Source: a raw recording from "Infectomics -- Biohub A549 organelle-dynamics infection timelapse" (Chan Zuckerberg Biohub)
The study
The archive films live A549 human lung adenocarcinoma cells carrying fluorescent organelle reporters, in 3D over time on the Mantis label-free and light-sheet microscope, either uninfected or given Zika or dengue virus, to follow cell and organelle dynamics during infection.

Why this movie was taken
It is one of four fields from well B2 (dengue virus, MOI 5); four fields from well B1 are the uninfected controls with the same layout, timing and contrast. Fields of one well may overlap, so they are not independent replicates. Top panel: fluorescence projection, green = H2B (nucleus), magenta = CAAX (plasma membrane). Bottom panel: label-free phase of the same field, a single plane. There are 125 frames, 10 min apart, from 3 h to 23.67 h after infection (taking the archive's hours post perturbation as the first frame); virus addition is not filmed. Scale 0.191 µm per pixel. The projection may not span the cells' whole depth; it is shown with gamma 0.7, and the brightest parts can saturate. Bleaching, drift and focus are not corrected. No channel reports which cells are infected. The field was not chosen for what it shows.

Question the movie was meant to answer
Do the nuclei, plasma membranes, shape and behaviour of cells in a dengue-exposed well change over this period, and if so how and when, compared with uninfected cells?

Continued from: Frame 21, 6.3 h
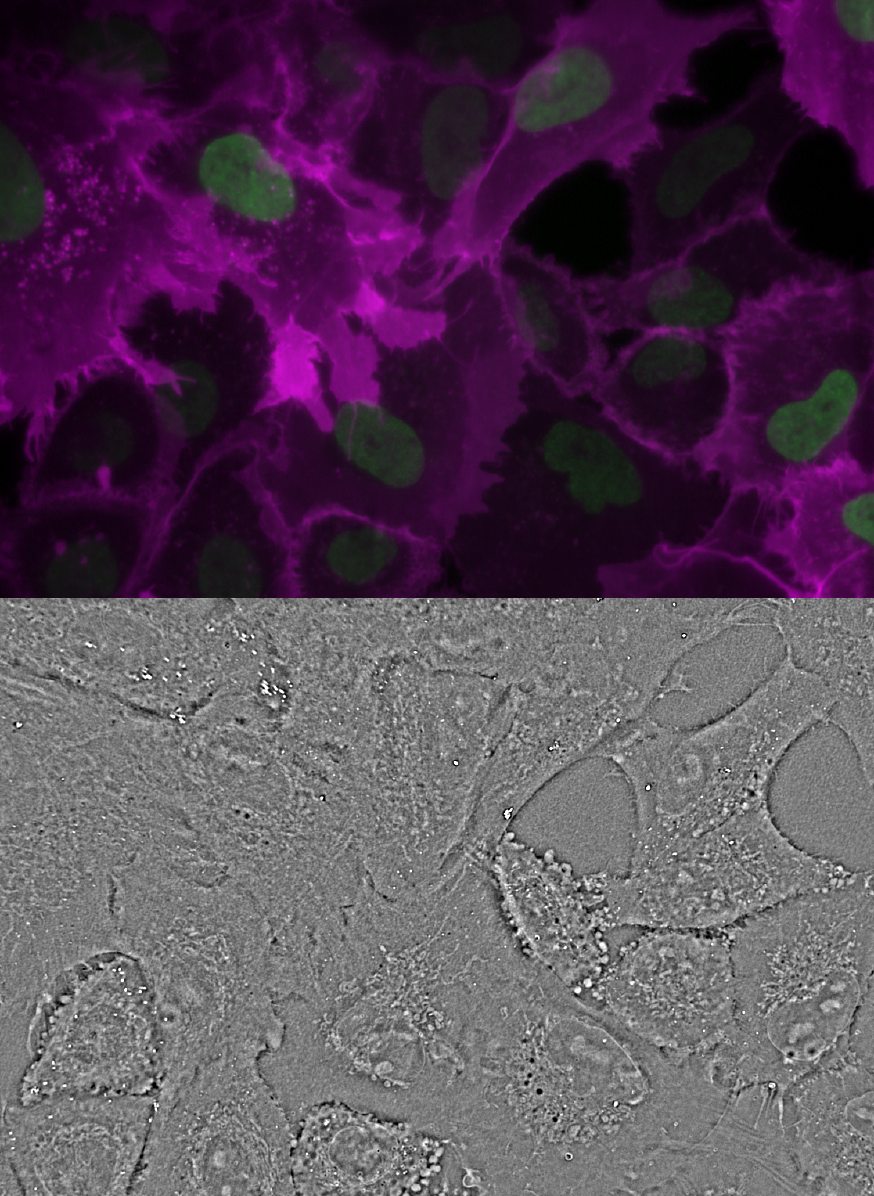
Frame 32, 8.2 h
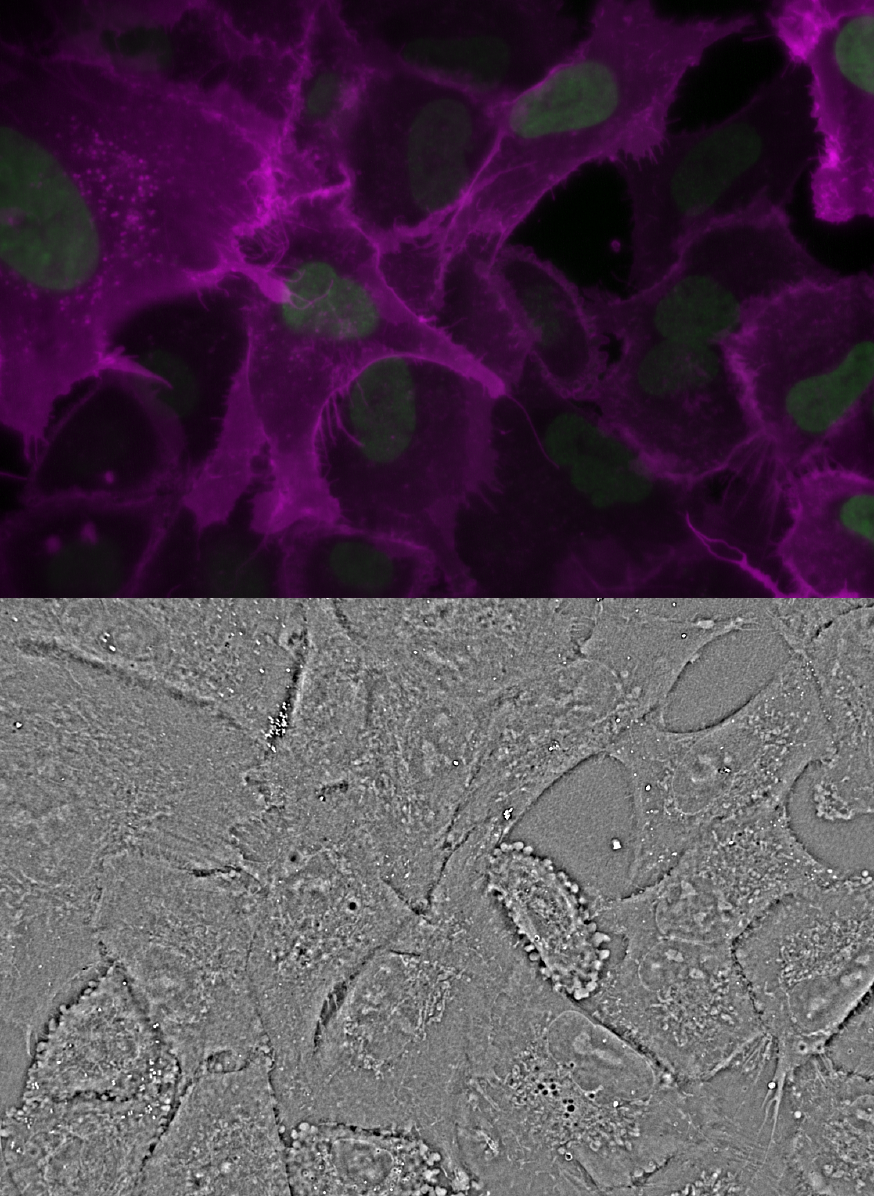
The cell with the bright nucleus has committed to migration: its nucleus travels about one and a half of its own lengths, roughly 28 µm, toward the broad flat cell, confirming that the body follows the front. The dense CAAX patch spreads into a lamella by 7.0 h, then the front divides into two arms around the neighbour's nucleus. By 8.2 h a smooth, concave edge spans them, trailing retraction fibres, probably because actomyosin tension pulls between two adhesive ends. Its nucleus becomes notched during the move, and the neighbour's nucleus turns upright, perhaps pushed or dragged. Behind, the large cell with perinuclear puncta follows, and a thin strand by 7.8 h gives way to a blunt process over the migrating nucleus.

The two daughters appear to become one cell again. The CAAX-bright border between them fades from about 6.8 h, is reduced to a short contact at 7.5 h and is gone by 8.0–8.2 h, when their nuclei abut inside one CAAX outline and no dividing line remains in phase. Furrow regression before abscission is the likeliest cause; overlap would normally leave two margins visible. The small central cell is narrower and more beaded, yet attached; blebbing is more likely, infection unproven.

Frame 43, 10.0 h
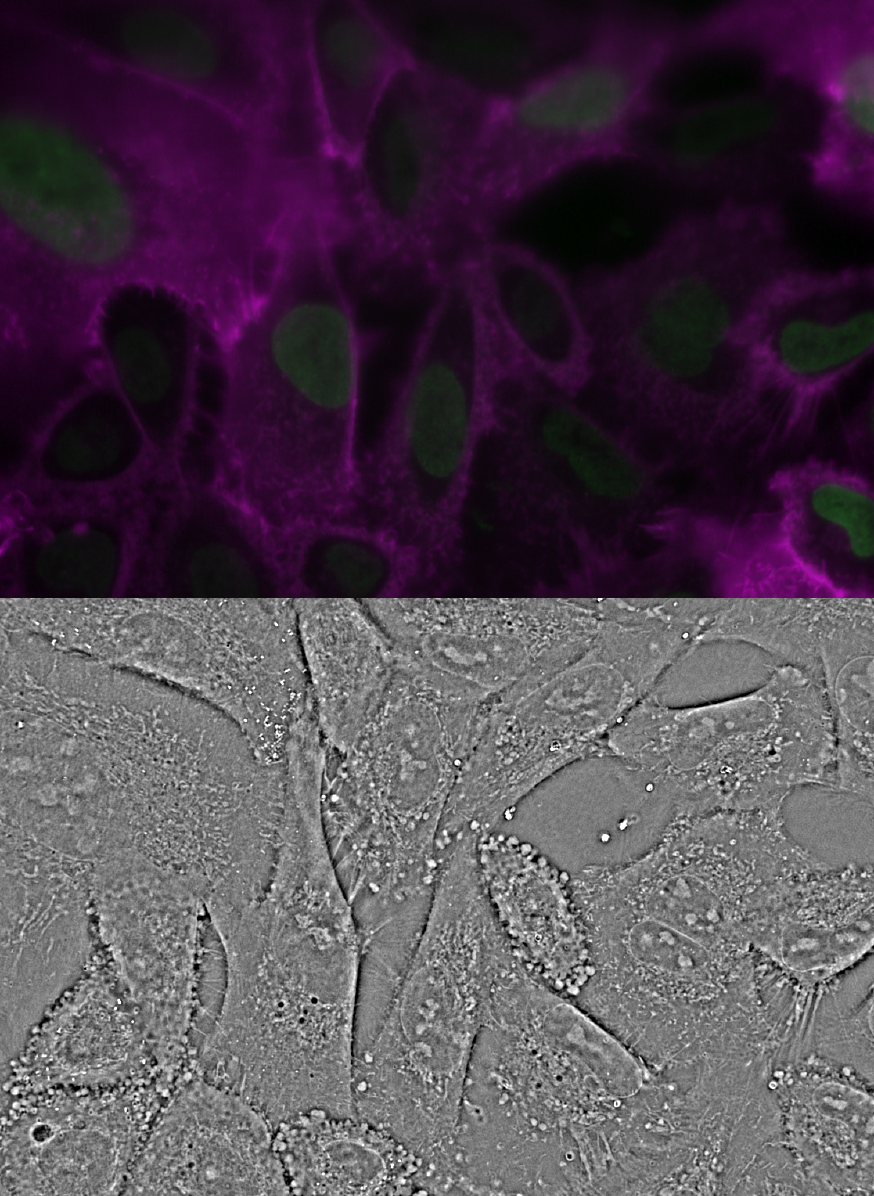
The migrating cell and the broad flat cell disengage, turning overlap into separation. The arms around the neighbour's nucleus withdraw by 8.8 h, and by 9.7 h a straight, taut margin faces a new gap. Both cells become narrower, and the neighbour's nucleus shifts away. Actomyosin contraction and loss of adhesion probably drive this; contact repulsion is possible. The migrating nucleus loses its notch as it turns upright, so that deformation was temporary. On its other flank, retraction fibres span a cleft that opens by 8.8 h. Behind it, the large cell's process broadens over the nucleus at 8.5 h, then clears it by 9.3 h.

The daughters' nuclei stay side by side in one spread body with no membrane between them, so a binucleate cell is now the better reading. The small central cell stays beaded but attached, and more cells at lower left and lower right now have beaded margins, suggesting wider blebbing or retraction. Fluorescence defocus makes the late loss of puncta and ruffles unreliable. Cells in uninfected fields bead and narrow by this time too, so this change alone does not point to dengue.

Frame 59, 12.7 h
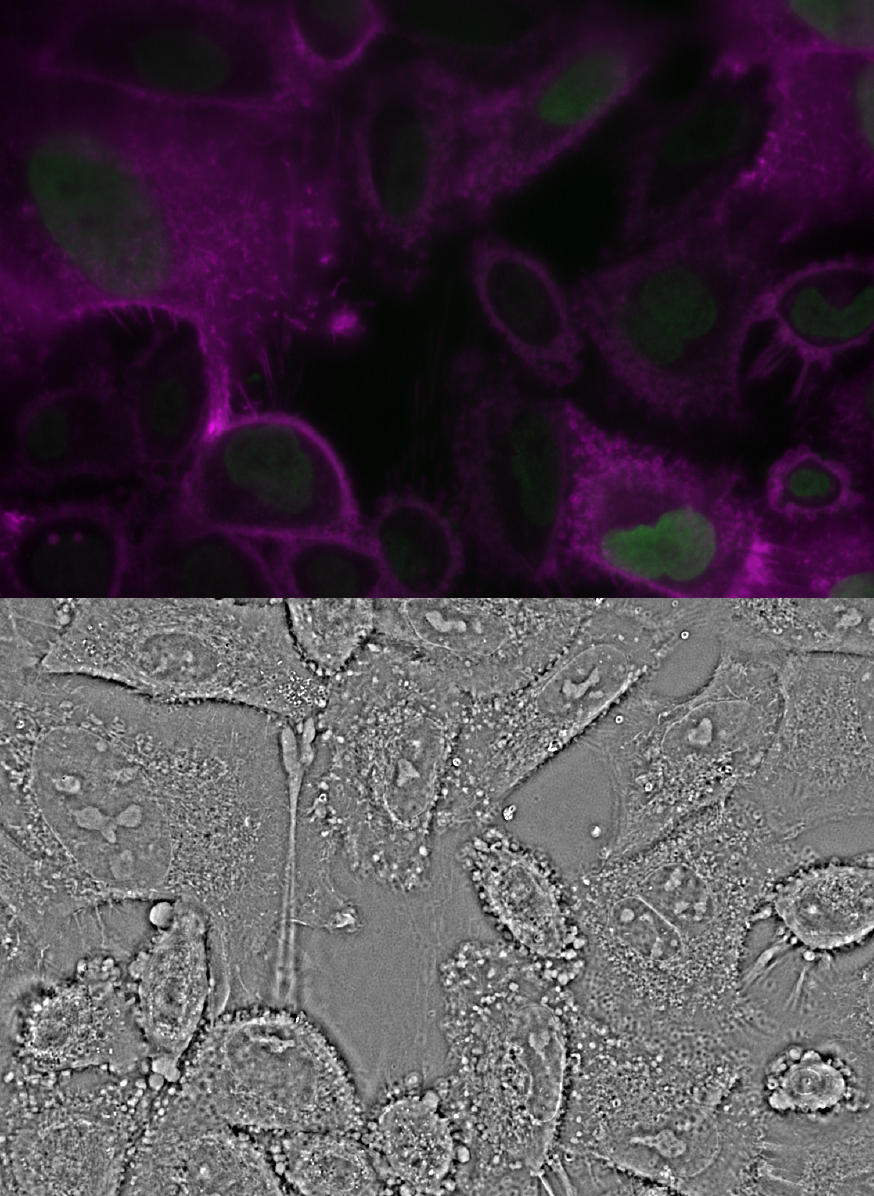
Adhesion loss and contraction are now widespread, and much of the sheet is drawing into thicker, more separate bodies. The migrating cell's rear tapers to a strand by 11.3 h and its body becomes triangular. Between 12.2 and 12.7 h it recoils quickly into a dome, leaving a long, forked tether and CAAX-labelled membrane fragments. The former broad flat cell is a spindle at 12.0 h, shortens by 12.2 h and is a rounded body by 12.3 h, later blebbed. Both withdraw the same way, so contact repulsion now seems less likely than myosin tension overcoming weakened adhesions.

The lower-right cell has rounded by 11.3 h and later bears large blebs around a small nucleus; large blebs also appear on a compact cell at left by 12.2 h. Chromatin neither fragments nor enters mitosis visibly, so this is stress or possible early death, not proven apoptosis. The daughters' nuclei, each with its own nucleoli, still abut in one spread cell, strengthening the binucleate reading.

Uninfected fields also form beaded spindles and rounded cells by this hour. Retraction of this kind therefore probably reflects, at least in part, light exposure or culture stress common to both wells, with dengue only a possible addition.

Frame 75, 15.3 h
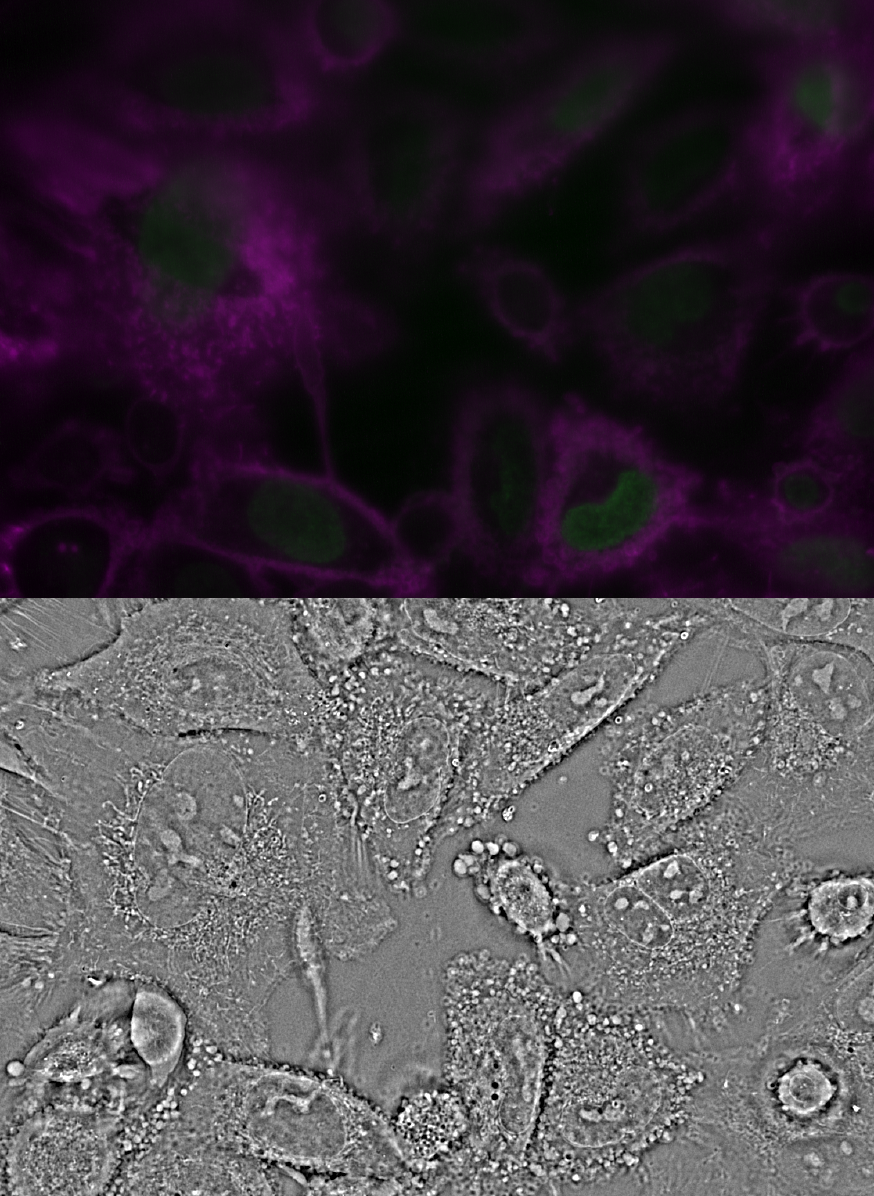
The cells are diverging: some keep contracting while others still spread and move. The large cell with perinuclear puncta pushes a ruffled, CAAX-rich margin into the gap by 13.2 h, and its nucleus turns upright and advances toward it by roughly half its length. The former migrating cell flattens from a dome into a spindle, so its recoil was not terminal and my picture of general breakup was too broad. Its tether swells into a single bulge, then loses its upper anchor between 14.8 and 15.3 h and shortens, probably by elastic or actomyosin recoil.

Elsewhere, the former broad flat cell is now a small granular body, the central cell's blebs enlarge at one end, and an upper-right cell withdraws into a beaded spindle by 14.5 h. The blebbed cell at left develops a large, smooth bulge, suggesting failing cortical or osmotic control and possible death. Dimmer H2B after 14 h accompanies fluorescence defocus, so it cannot show chromatin loss. Injury is uneven, as patchy infection could produce, but individual stress sensitivity could too.

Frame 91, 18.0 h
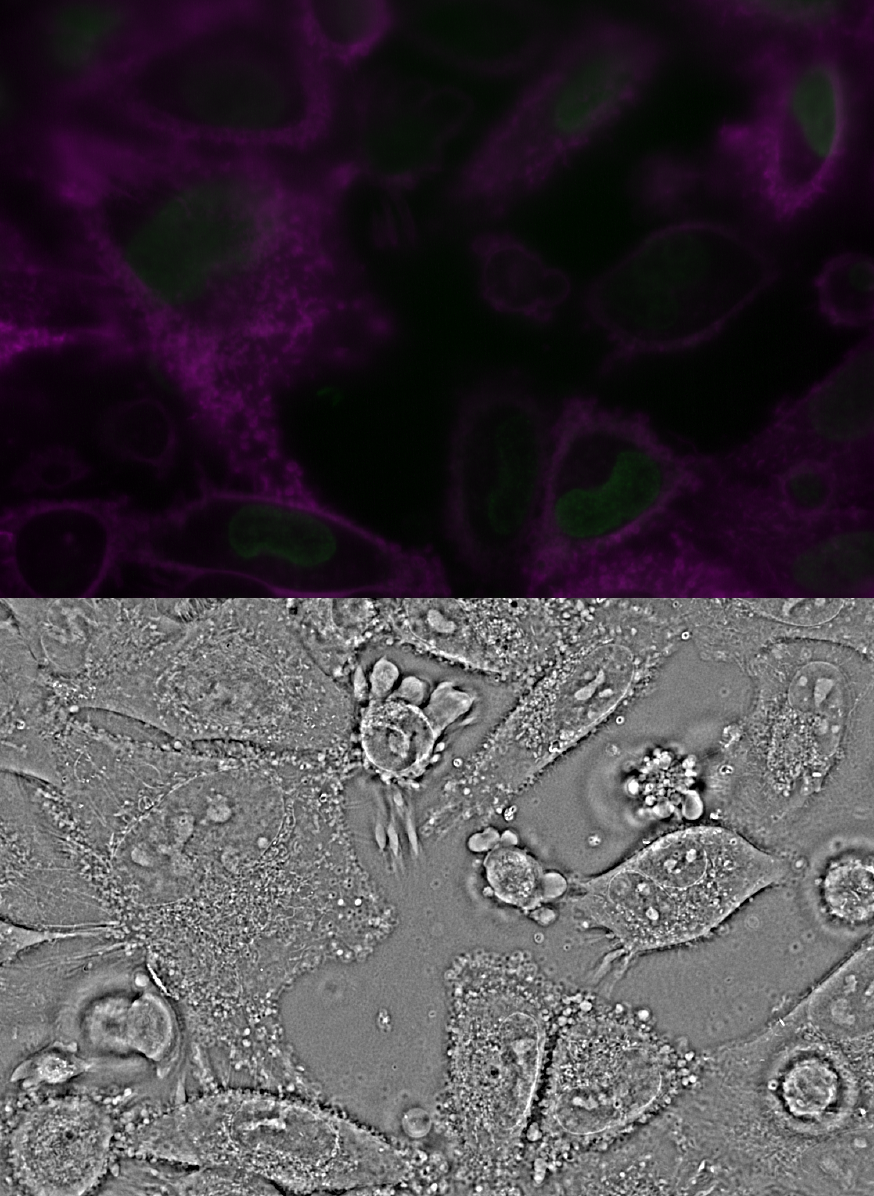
Several stressed cells now pass from gradual retraction into abrupt collapse, and two break apart, the first strong evidence of death here. The former broad flat cell, already a granular body, swells into large, clear vesicles by 16.2 h and is nearly gone by 17.2 h, leaving little attached. The beaded cell above the binucleate-looking cell is still spread at 17.0 h, a blebbing mass ten minutes later and a sphere beside a vesicle cluster at 17.5 h; by 18.0 h only the cluster remains.

A neighbour nearer the large gap contracts slowly, trailing retraction fibres, then rounds with large blebs between 17.7 and 18.0 h. Actomyosin contraction and membrane–cortex detachment probably drive this. Fragmentation suggests apoptosis, but dim H2B cannot show chromatin breakup, and the vesicles may reflect later lysis.

The binucleate-looking cell narrows into a spindle, while the large cell with perinuclear puncta keeps spreading into the gap. The lower-right round cell persists, so rounding need not mean imminent death. Dengue remains one possible cause.

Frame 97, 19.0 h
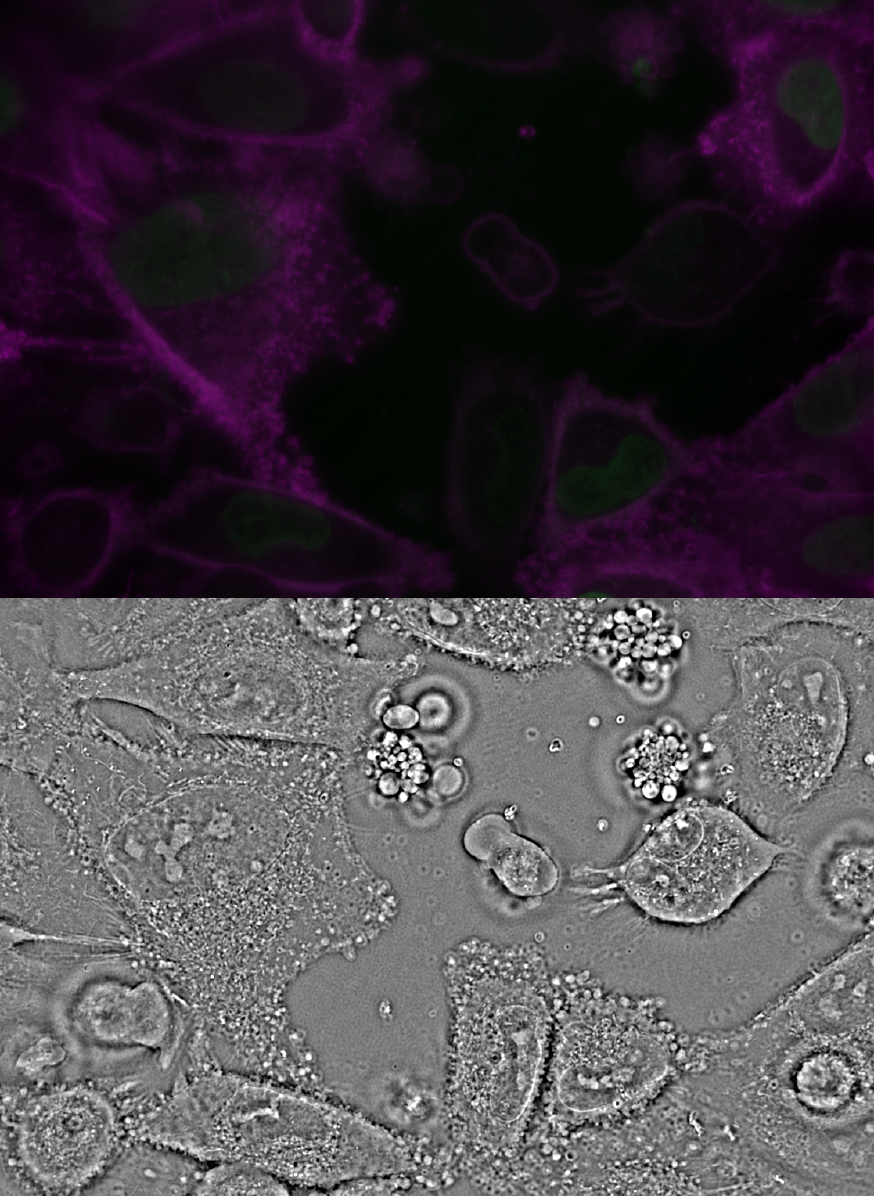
Two more cells collapse and break up, each within about 20 minutes, so death is spreading through cells that had already retracted. The rounded, blebbed cell beside the large spread cell throws out a long, finger-like protrusion at 18.2 h and is a vesicle cluster by 18.3 h. The beaded upper-right spindle, still elongated with a visible nucleus at 18.0 h, has contracted into a blebbing mass by 18.2 h and a similar cluster by 18.3 h. A small H2B spot within its cluster replaces the long nucleus, which suggests chromatin condensation and strengthens the apoptosis reading. Caspase-activated ROCK1 and actomyosin are known to drive such breakup, but caspases are not reported here.

The central blebbed cell behaves differently: its large blebs retract and reappear on different sides through 19.0 h, so its cortex is probably still contractile. The binucleate-looking cell shortens and thickens, trailing retraction fibres, while the large cell with perinuclear puncta stays spread. Severe retraction often precedes death here, but the trigger, dengue included, remains unknown.

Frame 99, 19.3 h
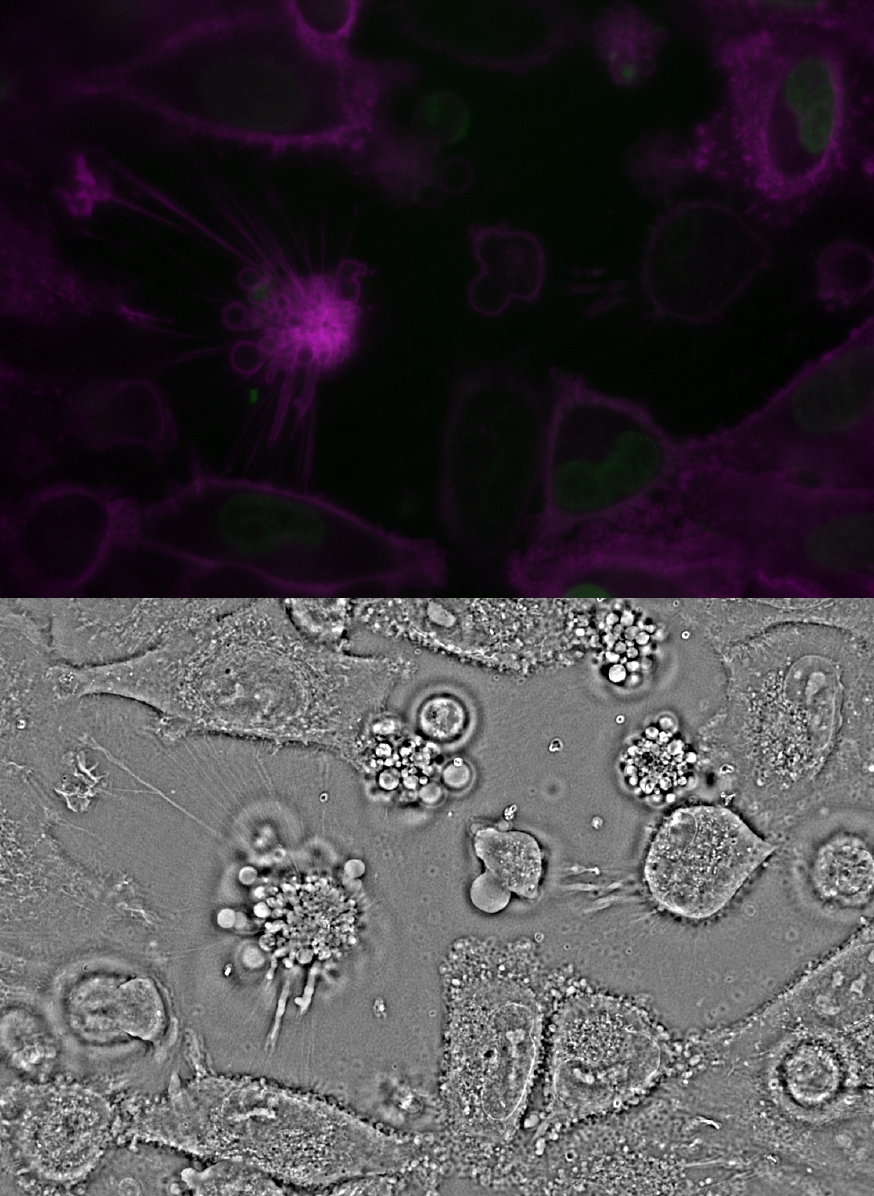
The large cell with perinuclear puncta, until now the best-spread survivor beside the gap, dies within about 20 minutes. It is flat with clear nucleoli at 19.0 h. By 19.2 h it has torn away from its upper and left anchors, trailing long retraction fibres, and its CAAX-labelled membrane is piled into a dense crescent on the gap side, probably a folded lamella. By 19.3 h it is a cluster of blebs and tubes, some still tethered. Its broad nucleus is gone, and small H2B-positive pieces lie in and beside the cluster. This fits apoptotic contraction with chromatin breakup, probably driven by caspase-activated ROCK1 and myosin, though incomplete depth in the projection could hide chromatin.

Prolonged retraction is therefore not a required prelude to death, as my last note might suggest.

The binucleate-looking cell rounds further and leaves its left-hand fibres behind, while its nuclear outline fades in phase. The central cell's blebs keep changing position. Dengue remains one possible trigger.

